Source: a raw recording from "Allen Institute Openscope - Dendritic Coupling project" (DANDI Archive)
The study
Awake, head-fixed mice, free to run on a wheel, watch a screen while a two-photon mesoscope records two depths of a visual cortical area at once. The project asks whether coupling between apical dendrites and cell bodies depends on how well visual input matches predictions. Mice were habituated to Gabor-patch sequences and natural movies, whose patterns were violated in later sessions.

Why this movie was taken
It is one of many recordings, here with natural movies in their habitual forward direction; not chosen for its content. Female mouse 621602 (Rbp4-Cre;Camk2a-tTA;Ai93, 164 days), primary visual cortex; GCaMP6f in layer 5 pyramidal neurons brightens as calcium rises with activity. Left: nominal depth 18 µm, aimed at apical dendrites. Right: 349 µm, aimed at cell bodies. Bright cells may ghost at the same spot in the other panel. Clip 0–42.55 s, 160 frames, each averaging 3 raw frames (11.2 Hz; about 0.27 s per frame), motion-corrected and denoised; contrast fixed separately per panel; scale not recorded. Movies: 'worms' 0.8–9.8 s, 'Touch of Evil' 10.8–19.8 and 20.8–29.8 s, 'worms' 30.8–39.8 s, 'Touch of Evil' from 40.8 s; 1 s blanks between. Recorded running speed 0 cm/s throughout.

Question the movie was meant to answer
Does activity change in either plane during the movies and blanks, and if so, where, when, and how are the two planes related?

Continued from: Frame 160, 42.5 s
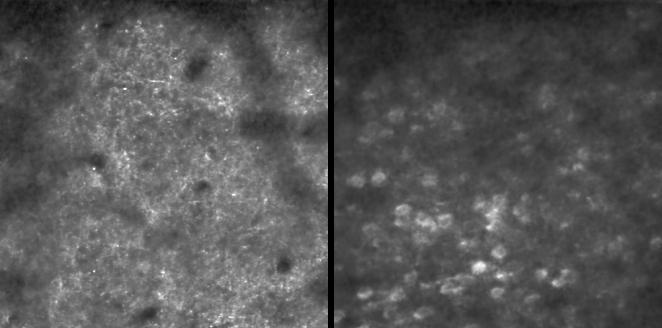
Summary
Layer 5 pyramidal neurons link deep cell bodies to tufts near the brain surface. When they spike, calcium enters and GCaMP6f brightens, then dims as calcium is cleared. In this still mouse, most firing was sparse and staggered: single somata flared at 2.7, 5.1, 11.0, 12.8 and 16.6 s, while neighbours changed little. Tuft branches lit up around 2.7–2.9, 7.0–7.8, 18.2–18.5, 20.3–20.9 and 23.8–24.9 s. Activity was low around 9.6–10.4 s and 25.7–27.6 s, then became denser and more clustered: new events per second roughly doubled in both planes after 28 s. Somata and scattered tuft segments flared together at 28.6–29.4 s and again at 31.3–31.8 s. At 35.1 s several somata reached or neared saturation while a forked tuft dendrite lit up; the dendrite was faint by 35.9 s, the somata mostly recovered by 37.5 s. Another tuft-rich event peaked at 39.3–39.6 s and was largely over by 40.4 s. At the last onset, two somata fired in turn (41.2 and 41.5 s) without a resolvable tuft partner.

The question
Largely answered for where and when, partly for why. Activity changes in both planes, in scattered somata and branches and not across the whole field. The clearest frames are 5.1 and 16.6 s (somata), 18.2 and 20.9 s (tuft), and 31.3, 35.1 and 39.3 s (both). Blanks showed no consistent response: quiet at 10.4 s, active at 20.3 s, quiet by 40.4 s, while the strong soma at 30.2 s had burst before its film ended. The planes rise together: counts of new events in each correlate without lag (r about 0.57, more than time-shifted copies), even after leaving out tuft positions over active somata. Single somata still flared without a visible tuft partner, as expected if weak somatic events fade on the way up; in other V1 work about 40% of layer 5 somatic events did, while almost all tuft events appeared in the soma [PMC6974354]. No trunk links the planes, and round tuft-plane patches over bright somata are probably ghosts, so coupling within single cells is not proven. Some cells repeated their latency after onset, but not with the film names as recorded, so scene drive is likely for those cells but not established. The large background shifts are added equally to both planes and are stray light.

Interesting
1. Some tuft events spanned a branch point (35.1 s) or spread over distant branches (39.3–39.9 s). At 39.6 s one forked tuft dendrite lit up directly above a soma that fired in the same frame; their different shapes argue against ghosting. These could be dendritic calcium spikes or back-propagating bursts. The calcium event is fairly certain, its origin and shared identity unknown. Sparse labelling with traced trunks, or tuft silencing during somatic recording, could separate them.

2. Several cells repeated precise latencies. A central-cluster soma and then the ring-shaped cell fired within a second of the onsets at 10.8, 30.8 and 40.8 s, never after 0.8 or 20.8 s. The ring-shaped cell and a lower soma peaked together 7.8 s into the first and third films (8.6 and 28.6 s), and the lower soma fired about 4.2 s into all four full films, weakly in the third. Stray light divides the onsets the same way. Either these cells follow brightness or scene changes common to those presentations, or the films shown did not follow the recorded order. Events are few and similar cross-film matches occur in comparison recordings, so confidence is moderate; checking the stimulus log and averaging many repeats would decide.

3. Wide two-plane clusters came mainly after 28 s, though the mouse never ran. Arousal or shared network input could fluctuate without locomotion. This is tentative from 42 s; pupil and facial recordings over many repeats, with tests for drift, would help.

